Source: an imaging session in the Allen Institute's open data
# A motor cortex neuron fades while its rewards keep coming

For twelve and a half minutes, one neuron in a mouse's motor cortex controlled the approach of a water spout. The mouse was rewarded on each of the first 56 trials, which looks like mastery. Yet the neuron, unusually lively at first, was becoming quieter, and by the last third of the session it fired bursts at a fifth of its starting rate. The successes hid this because the spout crept forward even when the neuron did not burst. When the creep became too slow to meet the deadline, the mouse began to fail.

The surrounding circuit kept a steadier rhythm. One group of cells fired as the water arrived, and nearly a third of all cells then fell quiet, some of them until the next trial began. The conditioned neuron shared this lull, and many of its largest bursts came just after it, often before the next trial had opened. The session shows how strongly collecting a reward organises upper-layer motor cortex, and that frequent reward need not strengthen the cell that is meant to earn it.

## The circuit and the experiment

Layer 2/3 of primary motor cortex combines input from sensory cortex, thalamus and its own recurrent connections, and passes the result to the deeper neurons that command movement. A brain-computer interface lets an experimenter choose which of these cells matters for reward. In a published version of this task, mice raised the chosen neuron's activity about 2.2-fold within 40 trials, while most other neurons changed little (Daie and colleagues, 2026, bioRxiv preprint, PMC12991118).

Here a head-fixed female mouse, nearly nine months old, sat in a tube while a plane 140 micrometres deep was imaged 58 times a second. Calcium-dependent fluorescence, an indirect measure of firing, was followed in 760 putative neurons, 210 of them with strong signals. The mouse carried a calcium indicator and a light-gated channel in cells of the Slc17a6 (VGLUT2) lineage, but had also received a virus that puts a second indicator into neurons generally. Most of the cells are probably excitatory, though no single cell's type is certain. Cells in the field had been stimulated with light for 19 minutes, ending ten minutes before the task.

On each trial the spout withdrew and a tone sounded. The brighter the conditioned neuron, the faster the spout returned. If it arrived within ten seconds, a lick released water. The neuron then had to be briefly quiet before another trial could start, typically four seconds after the water. The experimenter lowered the gain, the spout speed bought by a given brightness, three times: to 43%, 29% and finally 22% of its starting value. This divides the 75 complete trials into blocks of 12, 27, 17 and 19.

The mouse evidently knew the spout, licking about a tenth of a second after its arrival from the first block on. Its earlier training is not documented. Running, limb movement and pupil size were not available, so any response described below may partly reflect movement or arousal.

## The conditioned neuron faded while the spout kept coming

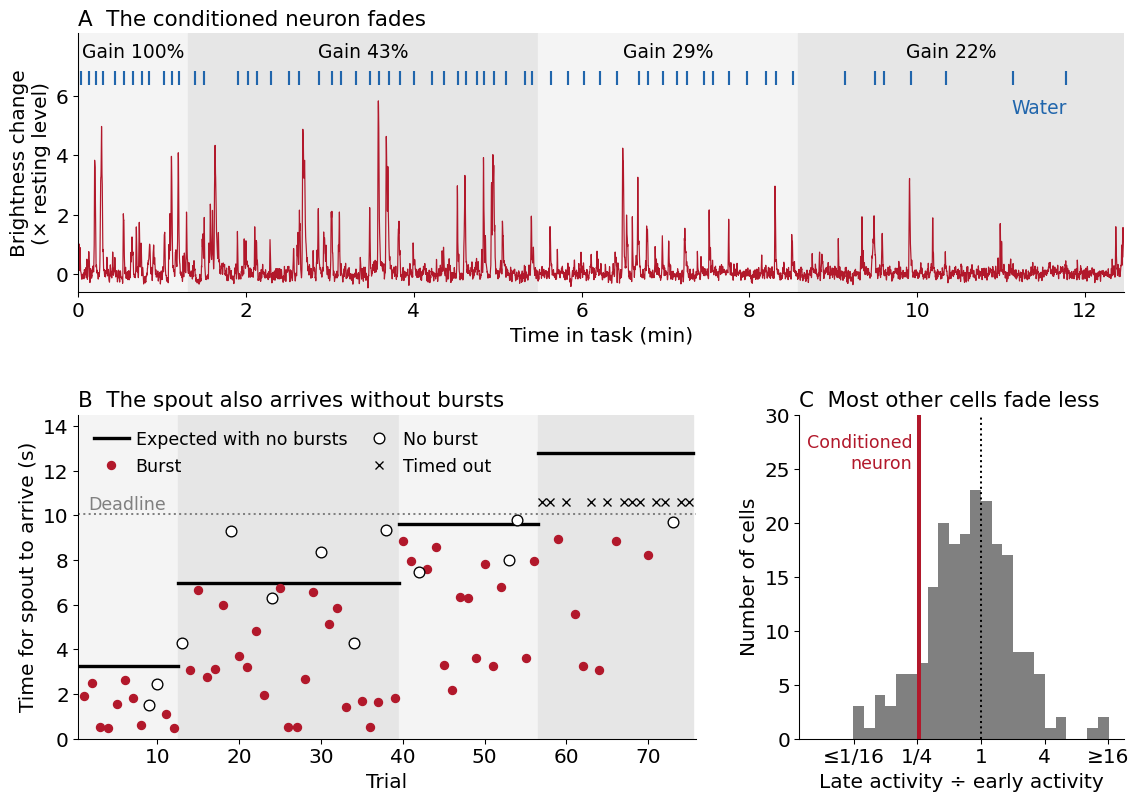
**1. The neuron started lively, then burst less and less.** A burst here means a rise in fluorescence of at least 75% above the resting level. The neuron produced 84, with a median rise of 160% and a largest of 580%. Across the four blocks their rate fell from 13.7 to 8.4, 5.8 and 2.7 per minute (panel A). The decline was under way before the first failure. None of the gain changes brought a clear compensating rise: the minutes before and after them held 13 and 12 bursts, 7 and 4, and 3 and 5.

Much of this fall was from a high start. In a dimmer, four-minute recording of rest before the task, the neuron burst about 5.5 times a minute. It therefore began the task at about two and a half times that rate, perhaps through arousal or earlier training, was back to it by the third block, and dropped below it only in the last. During three minutes of rest after the task, it did not burst once.

The cell was not simply bleaching or drifting out of focus. Its resting brightness stayed within about 1% over the last three blocks, and its median burst was as large in the last block as in the first, although the very largest became rare. The mouse still drank readily, licking about ten times per reward at the end, when the water valve stayed open a fifth longer, against eleven or twelve at the start. Longer gaps between rewards do not explain the fall either, since bursts thinned out even at matched times after a reward. But difficulty, elapsed time and water drunk all rose together, so the harder task need not be the cause.

Part of the decline was shared. After trial 39 the conditioned neuron kept 26% of its earlier activity, while the median of the other 209 strong-signal cells kept 81% (panel C). Only 23 of them fell further, and 85 rose. However, the 21 cells that were most active early kept a median of just 45%. A neuron picked for being lively is likely to calm down, so this one's fall was steep but not unique. Waning arousal or a gradually abandoned movement could each have withdrawn its input.

**2. For 56 trials, bursts made water come sooner but were rarely essential.** The neuron's resting glow sat slightly above the level at which the spout began to move, and ordinary flicker in the signal pushed it higher. The spout therefore advanced by itself. Adding up the neuron's brightness over time predicts the real arrival times well, with a correlation of 0.96 and a median error of 0.13 seconds. By the same rule, a neuron that never burst would have delivered the spout in about 3.2, 7.0, 9.6 and 12.8 seconds in the four blocks (black bars in panel B).

The third of these is marginal, enough to win roughly six trials in ten. Only the last exceeds the deadline, and that is where performance broke. The mouse succeeded on 56 of 56 trials in the first three blocks, failed the first trial of the fourth, and won only 7 of its 19. Twelve of the 63 rewards came with no burst, though some followed smaller rises. On a typical rewarded trial, creep supplied about half of the spout's travel in the first block and three quarters in the third.

Bursts did matter. Median arrival times in the first three blocks were 1.5, 3.7 and 7.5 seconds, all faster than creep alone. In the final block, 6 of the 8 trials with a burst succeeded, against 1 of the 11 without. Bursting thus became decisive only after it had become scarce. One plausible reason that it did not grow is that a few seconds saved was too weak an incentive when waiting worked too. This is a guess, as the session has no comparison without creep.

**3. The neuron was tied to the circuit about as closely as other lively cells.** The rest of the population predicted about a quarter of its fluctuations in stretches of time held aside for testing. That is more than for most strong-signal cells, typically a tenth or less, and similar to the other very active ones. Its correlation with the neuropil, the background glow of surrounding axons and dendrites, was an ordinary 0.11. Its best partners correlated with it at about 0.3. The one exception, at 0.70, may be a second neuron or a piece of the same one, and was left out of these comparisons.

Its ten closest early partners faded too. They kept between a third and about three fifths of their activity, depending on how it is counted, against about 70% for a typical cell's partners. The difference is within chance, and the partners of other very active cells fell almost as far. The neuron probably shared some of its waning input with other cells, but whether they formed a distinct team remains open.

## The largest bursts often began before the trial

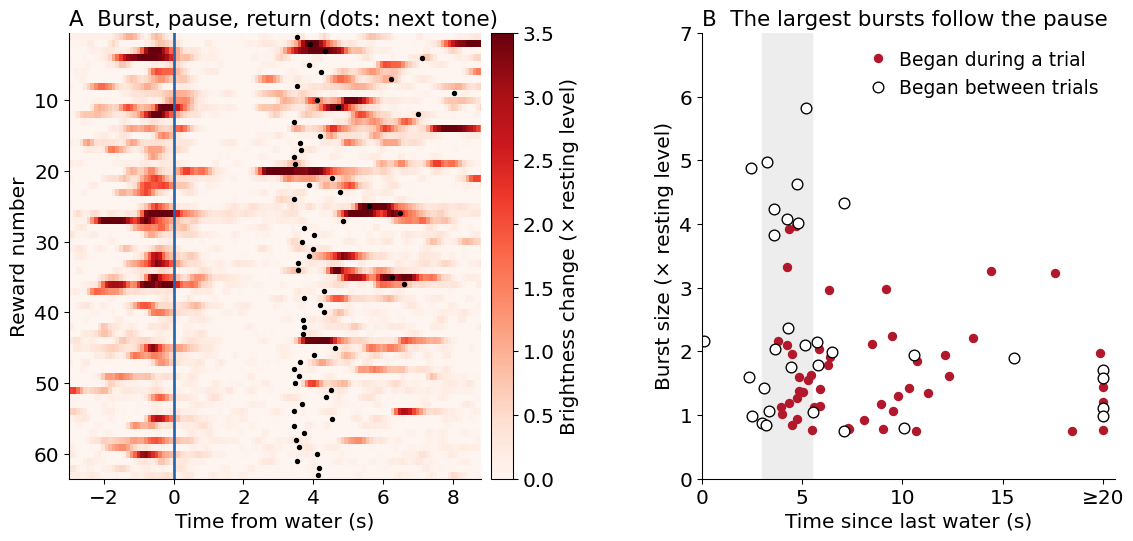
**4. After water the neuron paused, and its largest bursts often followed.** The dark band just before water in panel A is expected, because bursts bring the spout. What follows the water is more informative. Only 4 bursts began in the three seconds after the 63 rewards, where about 26 would be expected by chance. Exhaustion after a burst may not be the whole cause. A second burst followed within 1.5 to 4 seconds after 9% of rewarded bursts but 29% of unrewarded ones, a difference of borderline significance.

When the pause ended, bursts were only modestly more frequent than later on, but more of them were large. Of the 14 that exceeded a 300% rise, 10 began between 3 and 5.5 seconds after water, a window covering 21% of the session (panel B). Shuffling burst sizes within blocks puts about six there (p = 0.02). The window was chosen after seeing the data, and the excess is within chance if bursts that run together are counted as one, so the effect is only suggestive.

These bursts did not wait for the tone. Nine of the 14 began between trials, when the neuron could not move the spout, though most of those lasted into the next trial. Bursts of any size started about as often in the second before the tone as in the second after it, 13 against 14. The seven fastest successes, each taking only 0.5 to 0.6 seconds, all rode on bursts that had begun 0.3 to 1.7 seconds before the tone. They look like quick reactions, but the cell was already firing.

The neuron may rebound from inhibition, take part in a shift of posture after drinking, or anticipate the next trial. Because the tone usually followed water by about four seconds, this session cannot separate these possibilities.

## A volley at the water, then a lull

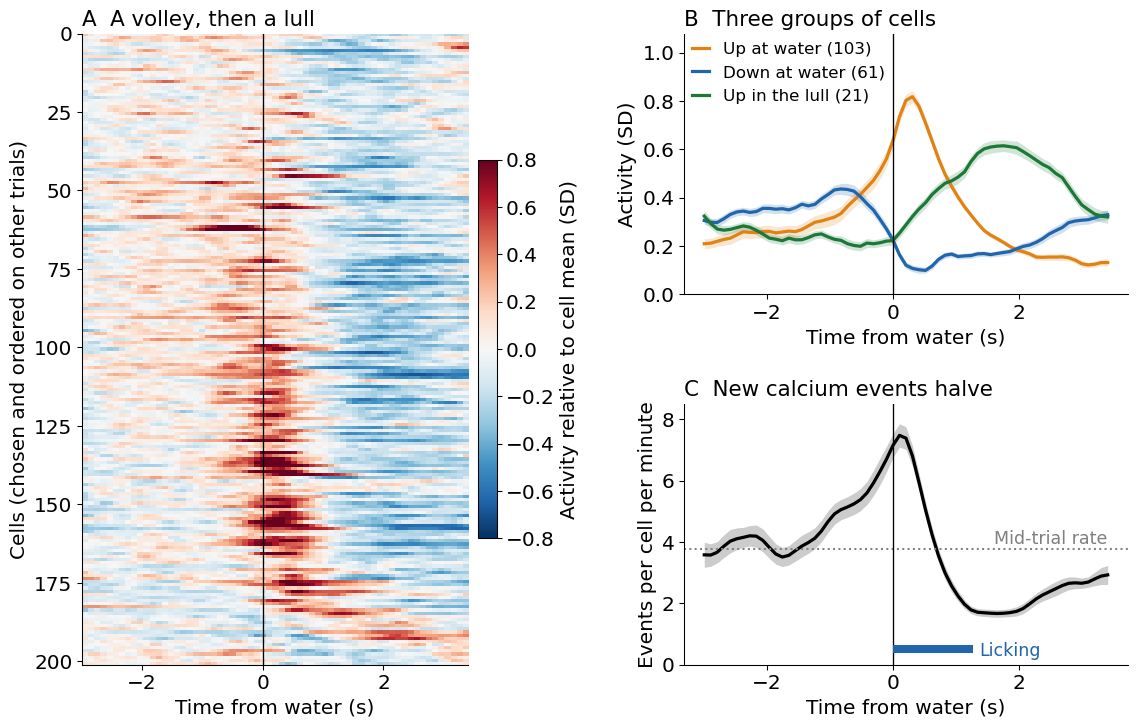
**5. Quieting was the most widespread response to reward.** In the first 0.7 seconds after water, 103 of the 760 cells (14%) became more active, typically peaking at 0.3 seconds. At the same moment 61 cells (8%), including the conditioned neuron, became less active. Then the balance tipped. Between 1.2 and 2.4 seconds after water, 227 cells (30%) were below their level just before it and only 21 (3%) were above. These counts exceed what shifted event times produce. The neuropil dims too, so the number of quietened cells ranges from about 170 to 420 with how much of it is subtracted, but they always far outnumber the rising ones. Panel A shows the pattern on trials that were not used to pick the cells. Activity is given in units of each cell's standard deviation (SD).

The lull was more than the fading of the volley. In 187 cells, activity sank below even the level seen during the wait in mid-trial. Among strong-signal cells, new calcium events began at 3.8 per cell per minute in mid-trial, rose to 7.2 just after water, and dropped to about 2 from 1 to 2.5 seconds after it (panel C). Slow dimming from blood flow would not readily remove so many new events. Brain motion from licking is also a poor explanation, since licking typically ended at 1.3 seconds and the lull was deepest at about 2. The affected group, picked on other trials, fell after 61 of the 63 rewards.

This differs from the published study of the task, in which population activity stayed elevated from reward until the next trial. That study used a slower calcium indicator, which could blur a short lull, but the mice may also have behaved differently.

The simplest mechanism is that the mouse stops fidgeting and reaching once it has drunk, and motor cortex loses the drive that accompanies those movements. Local inhibition could contribute. The 21 cells that rise as the others fall (green in panel B) are candidates, but they could equally be excitatory cells concerned with swallowing or holding still.

## The circuit follows the outcome, however it was earned

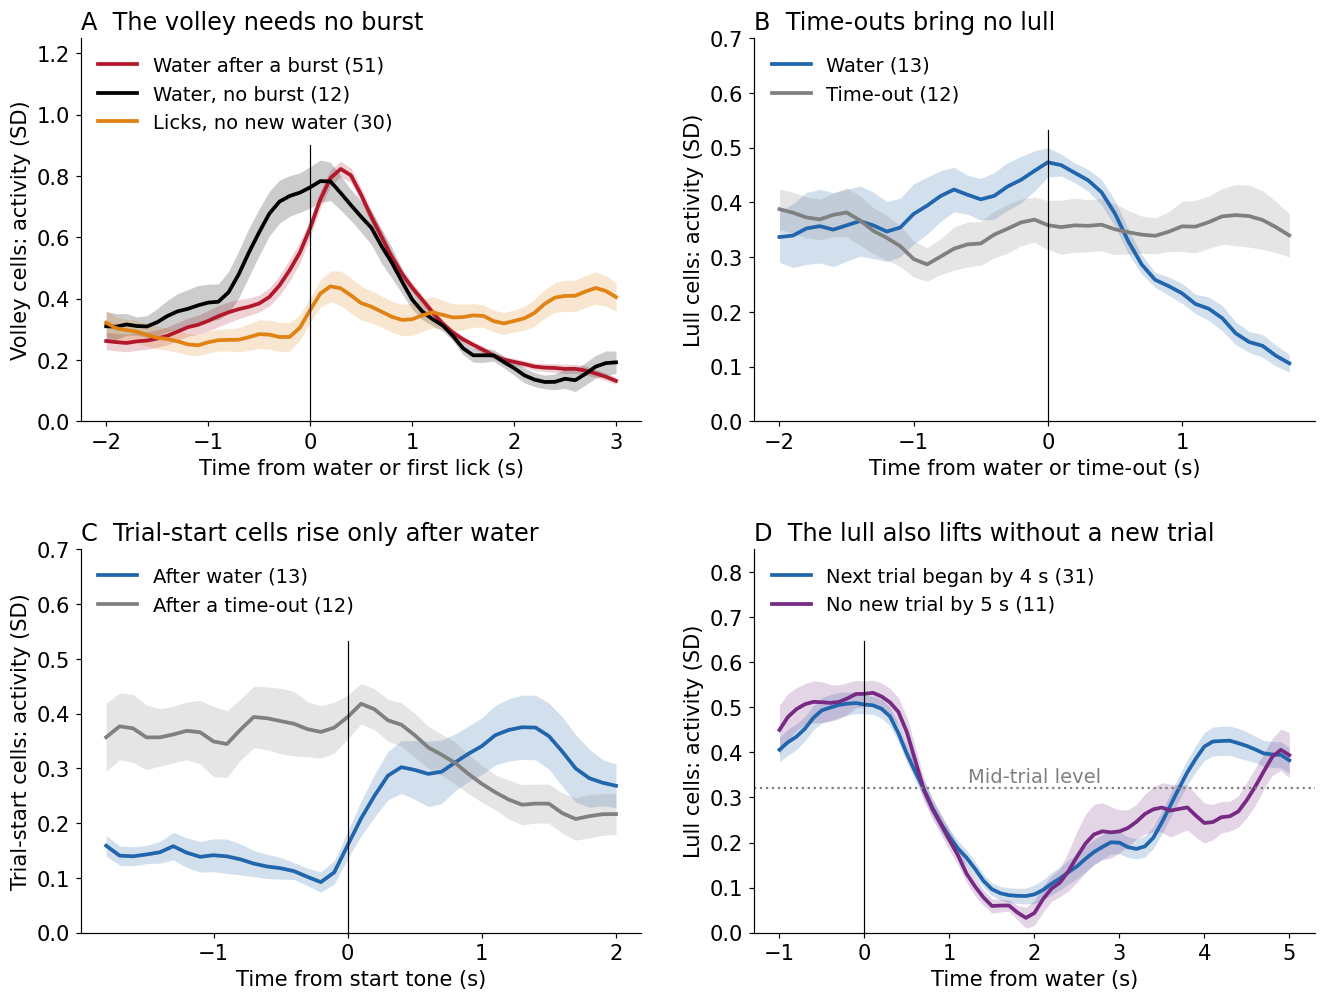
**6. The volley was much the same whether or not the neuron had burst.** The creeping spout provides a natural experiment, because some rewards arrived with no burst to earn them. The volley cells rose by 0.41 SD on those 12 trials and by 0.50 SD on the other 51, a difference within trial-to-trial variation (panel A). The volley is therefore not an echo of the conditioned neuron spreading through the network.

Its timing did differ. Without a burst, the volley reached half its height about half a second before the water. With one, it did so at about the moment of delivery (p of about 0.01 for the difference in early activity). The mouse also touched the spout ahead of its full arrival more often on burst-free trials, 75% against 43%. A slowly nearing spout probably gives more time to prepare and reach, which suggests that much of the volley concerns getting the water. Bouts of licking that released no new water evoked only a quarter of the response and no lull. They were much shorter, typically two licks against eleven, so they do not establish a pure reward signal.

Both volley and lull outlasted the conditioned neuron's decline. In cells chosen from the other blocks, the volley reached 0.72 SD in the first block and 0.60 in the last, and the lull's depth went from 0.38 to 0.29. Each lost less than a quarter while the neuron's burst rate lost four fifths.

**7. Much of the response to trial start was recovery from the last reward.** At trial start, when the spout withdrew and the tone sounded, 134 cells (18%) became more active and only 6 became less so. It would be natural to call them cue cells. But 91 of the 134 were cells that the previous reward had quietened.

The late failures test this. When a trial timed out, with no spout arrival and no drinking, no lull followed (panel B). Calcium events continued at 3.7 per cell per minute, whereas rewards in the same period cut them from 3.9 to 2.2. The next trial then found the circuit in a different state. Trial-start cells, chosen from the first 50 trials, stood at 0.12 SD before late trials that followed water, and rose by 0.14. After a time-out they already stood at 0.37 and did not rise, changing by −0.02 in the first second and then sagging (p = 0.02 for the difference in response; panel C). Only 12 time-outs support this reading, and the mouse may have been less attentive after them. The neuropil also tended to brighten at those trial starts, by about half the usual amount, so some input may still have arrived.

Trial-start cells largely stayed quiet until the trial came. Between four and five seconds after water they were at 0.47 SD if the next trial had begun, and at 0.20 if it had not. The wider lull, however, lifted by itself. The quietened cells as a whole had typically recovered halfway before the tone, and when the trial was delayed they regained their mid-trial level without it (panel D). Trial start seems to hasten a return to waiting that is already under way.

Early in the session it did more, driving trial-start cells well above their mid-trial level. Unlike the volley and lull, this response faded. On trials that followed water, in cells chosen from the other blocks, it fell from 0.37 SD in the first block to 0.15 in the last. The time-outs thus came when it was weakest, and its decline fits the guess that the mouse was growing less alert to each new trial.

## What the session adds up to

In this mouse, upper-layer motor cortex cycled through waiting, a brief volley at the water and a lull of a few seconds. That cycle depended on whether the mouse got to drink, with all the movement that involves, and hardly on whether the conditioned neuron had brought the water. The neuron itself followed the cycle, with no sign that the gain changes recruited it.

Simple reinforcement would predict that cells active just before water grow more active. That did not happen here. Early in the session the conditioned neuron was, as the task ensures, more concentrated in the two seconds before water than 98% of strong-signal cells, and it faded anyway. Across those cells, such timing did not predict later growth (rank correlation about −0.1, not significant).

One short session with three gain changes cannot show that this mouse was unable to learn, or that the creeping spout prevented it. It does show that a perfect success rate can coexist with a steady loss of the very activity being rewarded.

